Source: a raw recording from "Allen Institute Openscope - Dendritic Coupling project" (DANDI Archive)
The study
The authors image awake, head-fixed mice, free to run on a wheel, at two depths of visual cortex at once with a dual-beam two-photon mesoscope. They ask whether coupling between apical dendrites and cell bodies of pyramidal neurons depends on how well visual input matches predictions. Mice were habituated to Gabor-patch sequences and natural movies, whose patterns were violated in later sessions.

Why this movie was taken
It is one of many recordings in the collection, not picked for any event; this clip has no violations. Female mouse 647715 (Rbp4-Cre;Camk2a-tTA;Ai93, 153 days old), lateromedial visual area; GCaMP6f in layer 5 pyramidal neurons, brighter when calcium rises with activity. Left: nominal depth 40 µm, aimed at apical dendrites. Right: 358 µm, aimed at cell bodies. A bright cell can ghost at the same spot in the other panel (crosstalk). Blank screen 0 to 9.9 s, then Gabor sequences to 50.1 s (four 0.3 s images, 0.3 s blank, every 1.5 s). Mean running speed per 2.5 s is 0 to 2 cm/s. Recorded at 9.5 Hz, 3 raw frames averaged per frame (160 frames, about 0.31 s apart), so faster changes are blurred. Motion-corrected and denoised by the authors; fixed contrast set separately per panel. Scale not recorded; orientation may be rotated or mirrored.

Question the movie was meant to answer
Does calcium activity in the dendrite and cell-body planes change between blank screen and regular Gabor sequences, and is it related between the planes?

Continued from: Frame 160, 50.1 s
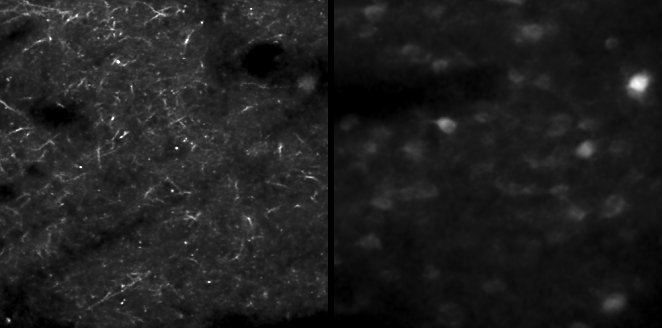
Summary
Layer 5 pyramidal neurons have cell bodies in the deep plane and normally send apical dendrites toward tufts near the pia. Spikes and dendritic calcium events can link these compartments, and GCaMP6f reports the calcium that enters each. During the blank screen a few somata already fired, sometimes together (2.5 and 9.5 s). The first Gabor sequence raised the background of both planes, peaking near 11.0 s in the deep plane, and recruited several somata. Activity then kept passing between small groups. The edge cell, dim at 0.0 s, was the brightest soma by 14.2 s and peaked repeatedly. The soma below the large vessel-like gap burst once in most sequences, usually about 1 s after onset, and the bright dim-group soma joined later.

In the tuft plane, groups of branches flared briefly while most of the arbor stayed steady. Two groups of thick branches are distinct: one around a small vessel-like gap (11.3, 14.5, 15.4, 36.2 and 37.5 s) and a second tuft (27.7, 29.3, 32.5, 36.9, 39.1, 46.0 and 47.6 s). Each probably reflects a single tuft invaded by bursts or dendritic calcium spikes.

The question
The movie answers this partly. Activity does change: both planes' backgrounds step up at the first sequence more than at any time in the blank, then largely settle, and calcium rises become about two to four times as frequent during Gabors. A same-mouse recording from the previous day shows a similar change at its first sequence. Running stayed near 0 to 2 cm/s, but arousal was not measured and each clip has one transition. The stimulus also paces activity. The soma below the gap peaks in 23 of 27 sequences, often weakly, and the faint background of both planes fluctuates with the 1.5 s cycle, though that background rhythm was not found in the other recording.

The planes are related in places. The second tuft's clear flares come with rises of the dim-group soma, but several rises of that soma bring no flare. The branch beside the large vessel often flares with the soma below the gap, with exceptions (24.9, 39.7 s). The gap-side tuft's flares come with rises of the edge cell, while many of that cell's bursts bring none. In V1, too, nearly all tuft events appear in the soma but about 40% of somatic events fade before the tuft (PMC6974354). These remain candidate pairs: the somata lie far from the branches, and shared input could produce the match. The round superficial glows at the edge cell's and dim-group soma's spots are probably crosstalk and do not count. Averaging to 0.31 s hides the order of fast events.

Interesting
First, the second tuft and the dim-group soma rise in the same frames at 27.7, 29.3, 32.2, 36.9, 45.7 and 47.3 s. I am confident of the shared timing, less so that they are one neuron. Volumetric tracing from tuft to soma would test it.

Second, the soma below the gap follows the sequence, typically peaking 0.7 to 1.1 s after onset, with weak or missing responses in the eighth, eleventh and eighteenth to twentieth sequences. Tuning to one Gabor in the sequence, or summation over it, would fit; showing the Gabors singly and in other orders would separate them.

Third, some events span many cells: tuft branches at 33.7 s with somata from 33.7 to 34.4 s, and upper and lower branches at 41.9 s with the upper-edge soma and others. Shared feedback or arousal input could reach both planes, but few events make this tentative. Faster imaging, pupil tracking and crosstalk-corrected traces over many trials could show whether they recur.

